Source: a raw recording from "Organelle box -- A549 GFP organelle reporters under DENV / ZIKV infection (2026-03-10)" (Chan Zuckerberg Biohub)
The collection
Live A549 human lung adenocarcinoma cells, each well carrying one GFP-tagged organelle marker, were imaged in 3D every 6 hours on a spinning-disk confocal, either uninfected (two replicate wells) or infected with Dengue or Zika virus, so that markers can be compared across conditions over time. Nobody chose this field for what it shows, and it may be uneventful.

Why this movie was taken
It is one uninfected control field, from well B5; this marker was also filmed in well A5 (uninfected), C5 (Dengue) and D5 (Zika). Left panel: GFP-tagged G3BP1, listed as a stress granule marker, as the archive's maximum projection, which may not span the cells' whole depth; shown at reduced size with gamma 0.7, and the brightest parts can saturate. Right panel: label-free phase of the same field, one plane, reconstructed from brightfield. Four frames, at 0, 6, 12 and 18 h after the first; 0.353 µm per pixel. Cells can move, divide or detach unseen between frames. No correction for bleaching, drift or focus was added. Fields of one well may overlap and are not independent replicates.

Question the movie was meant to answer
Without virus, how is G3BP1-GFP distributed in the cells, and do its distribution, the cells' shape or their number change over 18 h?

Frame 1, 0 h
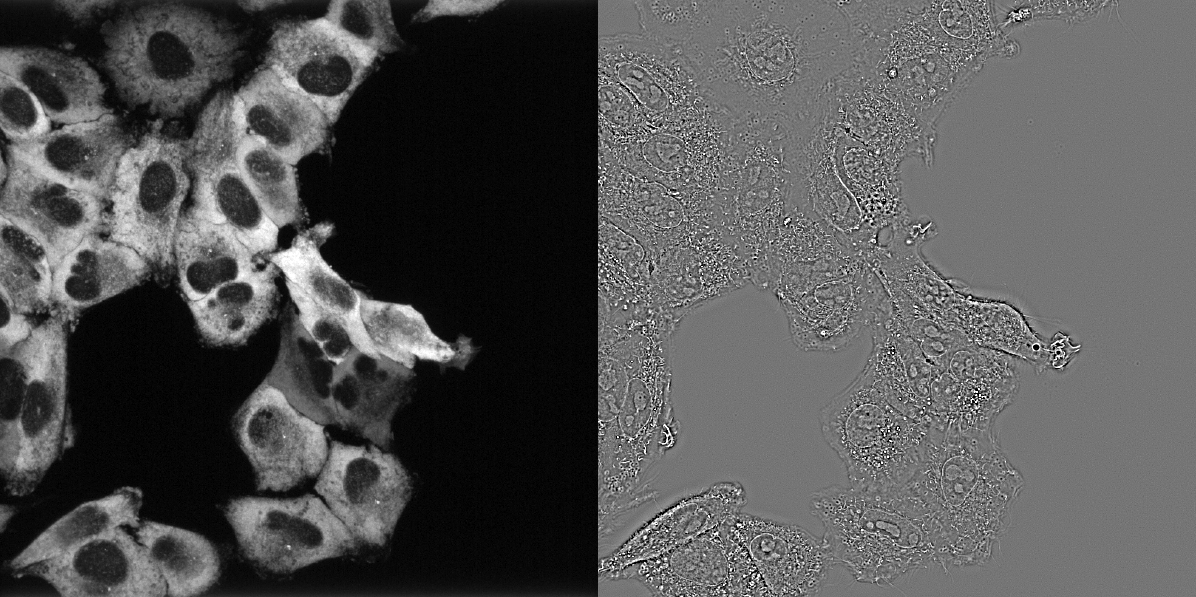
These are A549 lung carcinoma cells, an epithelial line that grows as a spreading, loosely joined sheet, here with open substrate still available around it. G3BP1 is a cytosolic RNA-binding protein. From other work, when stress stalls translation initiation and mRNAs are released from polysomes, G3BP1 promotes their condensation into stress granules [PMC10824102]. Flaviviruses, including Zika, are reported to limit that response [PMC6613768], so this uninfected field supplies the resting baseline.

At the start, the cells look largely unstressed by this marker: G3BP1-GFP fills the cytoplasm diffusely and is mostly kept out of the nuclei, which stand out as dark ovals. Roughly ten cells hold one or a few small bright puncta, but none shows the many large granules expected of a strong stress response. Expression or protein level probably differs between cells, as two adjoining dim cells, divided by a faint border, lie against much brighter neighbours, though the brightest, narrow cells may also be thicker.

Most cells are flat and spread, with nucleoli visible in phase. Several, including both dim cells, have lobed or multiple nuclei, and small round G3BP1-poor bodies beside some could be micronuclei or vacuoles, suggesting earlier faulty divisions in this cancer line. One bright, elongated cell ends in a crumpled tip over open substrate, probably a ruffling protrusion, though retraction is possible.

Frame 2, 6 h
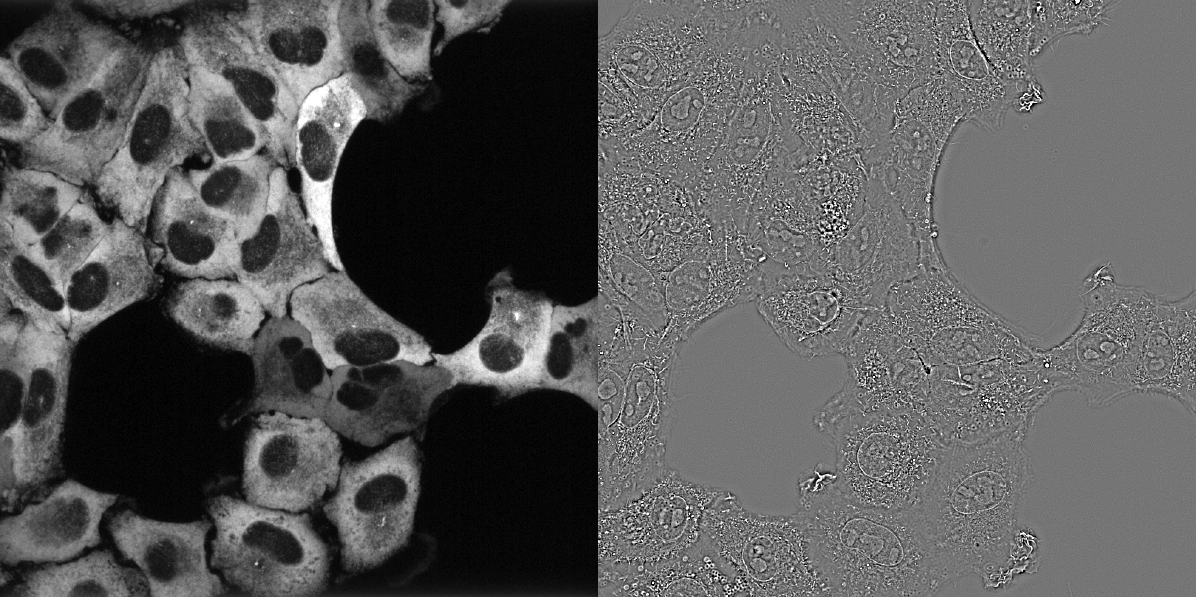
The cells have rearranged their sheet without mounting a stress response: G3BP1-GFP is still diffuse in the cytoplasm and kept out of nuclei. Several cells carry one or two compact puncta near the nucleus, some in a mottled, dimmer zone where packed organelles probably displace cytosol. These could be small granules or protein aggregates, but they are too few for a full stress granule response.

The cluster of narrow, bright cells has broken up. A flatter, dimmer cell holds its place, linked by a thin contact to cells now extending across formerly open substrate, while the field's brightest cell lies stretched along the free edge. Dispersal of the cluster could explain all three positions, with moves of roughly 40 to 50 µm, but six unseen hours and possible entry from outside the field make identities uncertain. The smooth, concave edge lined by that bright cell suggests actomyosin tension between adhesions.

Crumpled protrusions again tip several intact-looking cells, as expected of ruffling, migrating margins. The two dim cells remain side by side, each still with a lobed or divided nucleus, so neither their low G3BP1-GFP level nor their nuclear shape has reverted. Above the internal gap, two small cells with irregular nuclei meet along a straight border and could be new daughters, although no mitosis was caught.

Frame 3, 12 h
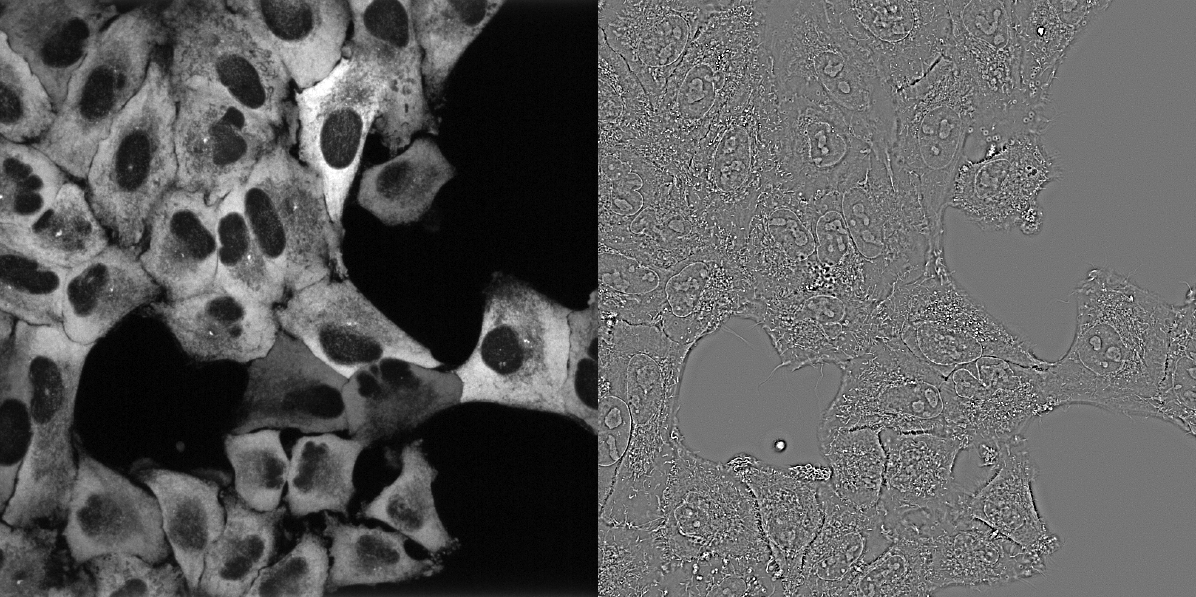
The population has probably grown by division while staying unstressed. Along the lower part of the sheet, about six cells have become roughly ten smaller, angular ones. Two lie side by side where one broad cell sat, and probably are its daughters. No mitosis was caught, so cells moving in from outside the field could also contribute.

The sheet is still rearranging: one central cell has intercalated, its nucleus shifting by nearly 20 µm to lie between two neighbours. A cluster of refractile granules, seen in phase beside its nucleus before and after, supports its identity. A dimmer cell with a ruffled margin now occupies the open substrate beside the brightest cell, interrupting the smooth concave edge. It probably crawled out of the sheet: a similarly dim cell lay beside the brightest one at 6 h and is no longer there, while the number of nuclei in that corner is unchanged. The internal gap has shrunk from about 4,000 to 2,500 µm².

G3BP1-GFP remains diffuse and cytoplasmic, even in the presumed new daughters. Many cells again have just one or two puncta beside the nucleus, in the mottled zone. That recurring position fits a small aggregate near the centrosome better than scattered stress granules, though this is a guess. The brightest cell's prominent punctum is no longer evident.

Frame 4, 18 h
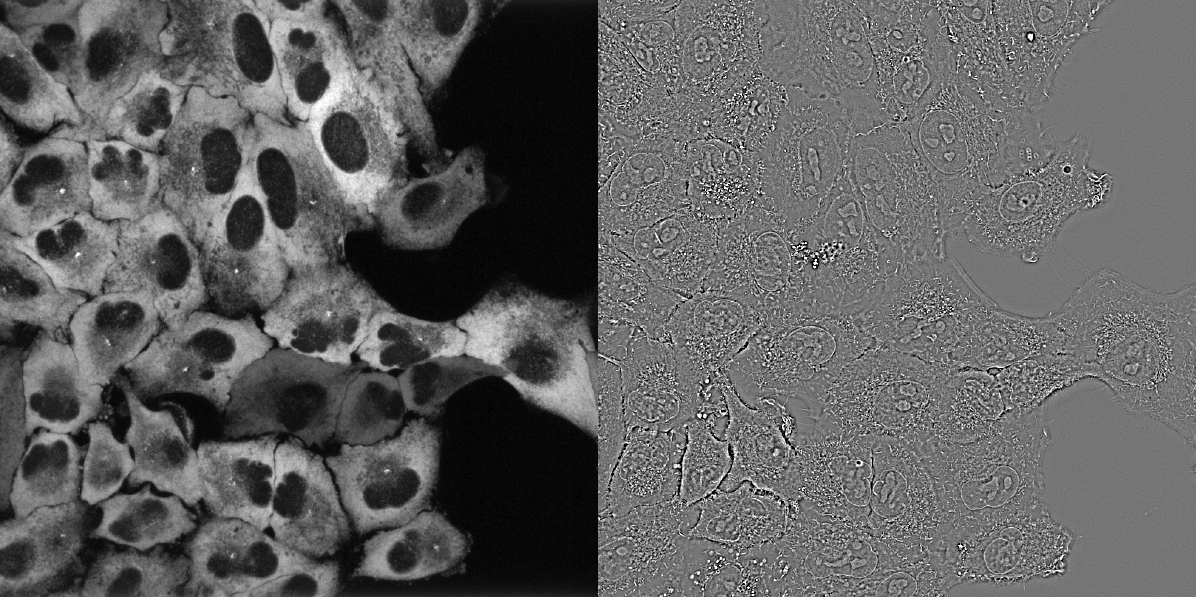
The sheet is closing its internal gap and filling the field, still without a stress response. Cells around the gap have spread or moved into it, leaving a remnant of about 200 µm² edged by a curved, ruffle-like margin. The dimmer outlying cell now touches the sheet beside the brightest cell.

Division probably supplies many of the extra cells, though again no mitosis was caught. One of the two dim cells has been replaced by two small, similarly dim cells, as expected if daughters share their mother's G3BP1-GFP level. Just above, a cell with one long, smooth nucleus has been replaced by two with lobed nuclei, and deeper in the sheet another smooth-nucleus cell has likewise given way to two small, lobed ones. Lobing may therefore appear at mitotic exit. It is not only a brief mark of recent division, however: two neighbours that were lobed at 6 h still are, and the dim mother had a lobed or divided nucleus in all three earlier frames. Persistent segregation errors remain a good explanation.

One cell keeps both its nucleus-side punctum and its small G3BP1-poor body, which favours stable structures, perhaps an aggregate and a micronucleus. Over 18 h, cell arrangement and number changed, but G3BP1 stayed mainly diffuse and cytoplasmic.

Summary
G3BP1 is a cytosolic RNA-binding protein. From other work, it promotes condensation of mRNA released from polysomes into stress granules [PMC10824102]. These uninfected A549 cells showed no such switch in any frame: G3BP1-GFP stayed diffuse in the cytoplasm and largely outside nuclei, with only small puncta. In a Dengue-infected field with the same marker, some cells hold dozens of bright foci by 12 and 18 h, so such a change would have been visible here.

Meanwhile, the epithelial sheet rearranged and filled in. At 0 h, spread cells bordered open substrate, with brighter, narrow cells among them. By 6 h, that bright cluster had broken up and a thin contact linked the sheet to cells on the other side of the open area, probably through migration and spreading. By 12 h, smaller, closely paired cells had appeared along the lower sheet, probably daughters, one central cell had intercalated between neighbours, and a dimmer cell had probably crawled onto substrate beside the brightest one. The internal gap shrank from about 4,000 µm² at 6 h to 2,500 at 12 h and 200 at 18 h, and more paired cells had lobed nuclei. Division probably drove much of the increase in number, but no mitosis was caught and immigration could contribute.

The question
This movie answers partly. G3BP1-GFP is mainly diffuse and cytoplasmic in all four frames, at levels that differ between cells. Many cells carry one or a few small puncta, but none shows the many large granules of a strong stress response. Puncta become more numerous as cells fill the field, but not per area of cytoplasm. Visible cells rose from about 33 to about 44 by rough count, including cells cut by the edges. Cell-covered area rose from a little over half of the field to about four fifths, so the average area per cell did not fall: small, angular cells appeared locally at 12 and 18 h while others spread.

Brief granule responses between frames could be missed, the projection may omit some puncta, and one field cannot represent the well or give a division rate.

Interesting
1. Lobed nuclei occur in many small, neighbouring cells at 12 and 18 h, and twice by 18 h two lobed cells replaced one with a smooth nucleus. Lobing may arise at mitotic exit, but in tracked cells it lasted at least 12 h, and one cell was lobed well before two cells replaced it. Persistent segregation errors or crowding are therefore serious alternatives to a brief post-mitotic stage. Confidence is moderate to low. Imaging a histone marker every few minutes would show whether lobing follows division and resolves.

2. Single or paired puncta recur beside nuclei, often in a mottled zone. They could be aggregates near the centrosome, small granules or autofluorescent lysosomes. The position is fairly clear, the identity uncertain. Untagged cells, centrosome, lysosome and poly(A) RNA labels, and cycloheximide, which dissolves typical stress granules, would separate these.

3. A dim group persists within the brighter sheet: two cells at 0, 6 and 12 h, three by 18 h, at about a third to a half of the average cell signal throughout. Daughters may inherit a low G3BP1-GFP level through a clonal difference in tagging or expression. Confidence is moderate that level is stable, low about cause. Lineage tracking, then sorting dim cells and measuring tagged and total G3BP1, would test this.

